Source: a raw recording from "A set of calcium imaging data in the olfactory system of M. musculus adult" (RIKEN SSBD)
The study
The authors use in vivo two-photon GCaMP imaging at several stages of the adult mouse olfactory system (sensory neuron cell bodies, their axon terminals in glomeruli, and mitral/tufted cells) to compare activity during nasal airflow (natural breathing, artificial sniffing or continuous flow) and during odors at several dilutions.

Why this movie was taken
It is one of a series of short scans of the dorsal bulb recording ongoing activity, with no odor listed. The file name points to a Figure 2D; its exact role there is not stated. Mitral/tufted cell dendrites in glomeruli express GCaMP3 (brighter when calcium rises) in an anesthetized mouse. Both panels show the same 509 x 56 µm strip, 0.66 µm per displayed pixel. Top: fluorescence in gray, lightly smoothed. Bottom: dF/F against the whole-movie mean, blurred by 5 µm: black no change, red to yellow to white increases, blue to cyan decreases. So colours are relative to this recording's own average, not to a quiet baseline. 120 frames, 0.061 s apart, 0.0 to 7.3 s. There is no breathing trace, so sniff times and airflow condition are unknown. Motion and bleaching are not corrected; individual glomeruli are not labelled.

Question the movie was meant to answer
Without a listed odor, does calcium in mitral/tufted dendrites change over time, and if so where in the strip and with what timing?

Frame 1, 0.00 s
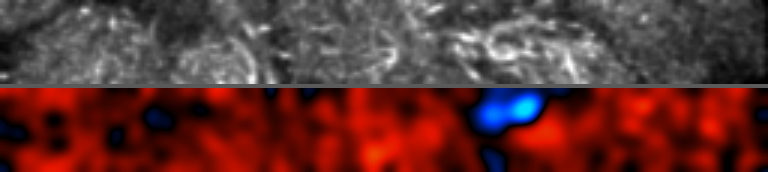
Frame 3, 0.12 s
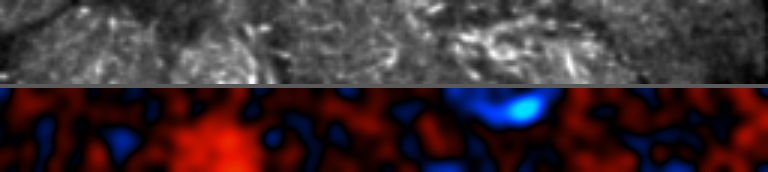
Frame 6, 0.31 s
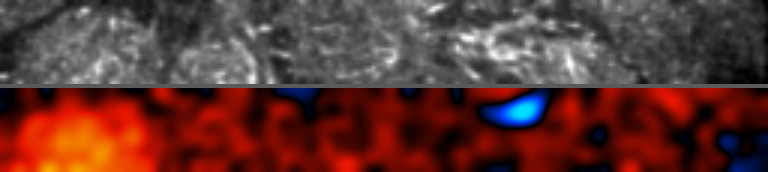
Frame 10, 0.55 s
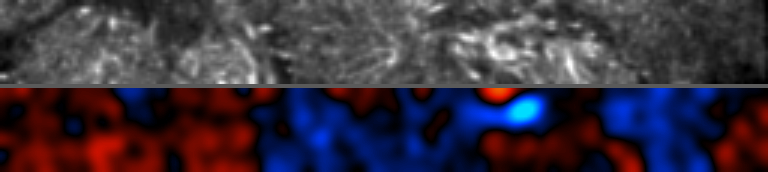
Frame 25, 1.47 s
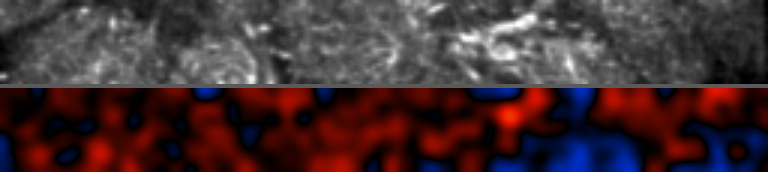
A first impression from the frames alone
One dendrite switches slowly between two brightness states and ignores its own tuft's rhythm. Seen: the dendrite is low at 0-1 s, raised about 1.3-3.2 s, low about 3.3-4.9 s, raised about 5.0-6.8 s, then low again. Similar phases last roughly equally long and return to similar levels. Neighbours a few micrometres away follow the 0.35 s beat with much smaller swings. Established: mitral cells can be bistable, with up and down states, and cells sharing a glomerulus are often coupled. Inference: this could be up/down switching in one cell that is poorly coupled to its tuft, or a dendrite passing through to another glomerulus. About two cycles cannot show that it is periodic. Slow focus drift along an inclined process remains possible.

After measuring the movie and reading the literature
One nerve cell branch brightens slowly, twice
In an anesthetized mouse's smell centre with no odor listed, one nerve-cell process, which may include its cell body, brightened twice for one to two seconds, probably from calcium, while the bright branches beside it showed no such rise and flickered about three times a second.

What cannot be tested here comes first: there is no z-stack, inert label, voltage record or second recording of this field, and the claim rests on one process and two events.

The brightening is real and belongs to one object. A process about 35 um long, with a wide end that may be a small cell body, rises by about 65% twice in 7.3 s, peaking near 2.3 and 5.8 s. None of 70 other bright spots in the strip shares the change, and none of 22 in the same tuft region. Drift is under 0.05 px SD and neighbours' sharpness hardly changes.

Could processing have produced it? The coloured panel is relative to the movie mean and blurred by 5 um, so its red and blue phases exaggerate two states; I measured the gray panel instead. Display clipping flattens the tops, so amplitudes and kinetics come mainly from unsaturated pixels. Light smoothing cannot make a seconds-long change in one process. A single optical plane leaves focus change possible, about 10%.

Three parts of the first description change. The bright loop stays flat (0.93-0.98), so the process is not shown to belong to that tuft; it may cross or abut it. Two states are undecided: displayed brightness changes over about a second, but a two-level drive smoothed by a slow indicator fits the wide end best, while the thin process prefers smooth humps. And 'ignores the rhythm' is too strong: the wide end has a weak 2.85 Hz beat, 1.3% against 5.4% in the right-hand tuft, above every other frequency tested; the thin process has no clear one.

The thin part falls 0.25-0.30 s before the wide end in both events, as expected if calcium clears faster from a thin process (inference). The rises show no consistent lead, and fall times are uneven point by point, so this is moderate support for calcium over focus.

Under one rule, slow events appear in all three other movies, in 11 regions, but none has two; over all four movies 1 of 13 does. Slow private events look common, while the pair is a single case and no evidence of periodicity.

The nearest precedent opened is bursting mitral cells in mouse slices, 2.1 s bursts at 0.3 per s. What remains new is one in vivo example. The source paper was not found, so whether it plots this process is unknown.

Conclusion: probably two spontaneous burst-like calcium episodes in one process. Bistability, periodicity and independence from its own tuft are unproven.

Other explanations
1. True up/down switching of a bistable cell: about 25%, raised after the model test. For: two-level input with smoothing fits the wide end best; an ad hoc deconvolution gives rough plateaus at about 1.0-2.4 and 5.0-5.8 s; mitral bistability is cited (Heyward 2001, reference list seen). Against: the thin process prefers smooth humps, displayed brightness does not jump, and a sustained burst gives the same trace. Only voltage can decide.

2. Axial focus change along an inclined process: about 10%. For: no z-stack or inert label; the wide end's centroid shifts about 2-3 px. Against: 0 of 22 bright maxima in the same region change with it; thin and wide parts fall at different times. A centroid shift is also expected when a process brightens over fixed background.

3. Slow vascular or movement artefact: under 5%. No in-plane drift, neighbours flat.

4. Network-wide slow wave: under 5%. Slow correlation 0.21 with the loop, -0.43 with the right-hand tuft, 0.10 with the glomerulus at x 300-400.

5. Glomerulus-shared long-lasting depolarization (a variant of the best explanation, about 10% of the 75%). Such events are described as synchronous among cells of one glomerulus, but the loop does not take part, so the process would have to belong elsewhere.

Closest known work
Nearest: PMC11275187 (opened, passages). Mitral cells in mouse slices fire spontaneous bursts of about 2.1 s at about 0.3 per s, on long-lasting currents reported not to be all-or-none. Same: duration and spacing. Differs: slice patch clamp. Left as new: only one in vivo calcium example, in one process beside tuft dendrites that do not share it.

PMC8982644 (opened, passages): mitral bursts separated by silent periods, largely intrinsic, rat slices. No calcium, not in vivo.

PMC6597857 (opened, passages): sister tufted cells of one glomerulus differ in inhalation-linked timing, and baseline activity of single cells could fluctuate over a trial. Same: difference within a glomerulus, in vivo. Differs: odor and inhalation-triggered averages, GCaMP6f or jRGECO1a.

PMC3578271 (opened, passages): about 90% of odor-responsive juxtaglomerular neurons fire without odor, but no spontaneous glomerular neuropil transients except with deep breaths. Differs: bolus-loaded dye, neuropil averages.

PMC7244196 (opened, passages): infra-slow calcium rhythms in accessory-bulb mitral tufts. Differs: another bulb, synchronous within ensembles.

PMC3610170 (opened, passages): sniff-locked anesthetized mitral/tufted signals; no slow single-process events in the passages read.

PMC3432043 (not opened): respiration-related membrane oscillations.

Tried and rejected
- Locking to the 2.85 Hz beat: the phase test (p 0.07-0.79) has little power, since it gave p = 0.30 for tuft against glomerulus at x 300-400 despite a locking value of 0.92. Replaced by comparison with other frequencies, with known beats added. An added 2% beat exceeded the off-frequency maximum in 5 of 6 phases in the wide end and 4 of 6 (threshold 1.6%) in the thin process, so a weak or cancelling beat could be missed.
- Two-level test by thirds of the range: cannot exclude switching behind a slow indicator; replaced by model fits, which split between wide end and thin process.
- Soma identification: the wide end spans roughly 19 x 13 um with blur (my reading of); small soma or oblique dendrite, undecided.
- Left-hand branches at x about 450-455: r 0.67-0.68, circular-shift p 0.00 and 0.07; two cycles make this weak, not claimed as the same cell.
- My first count of repeats, picked by hand, was replaced by one rule for all movies.

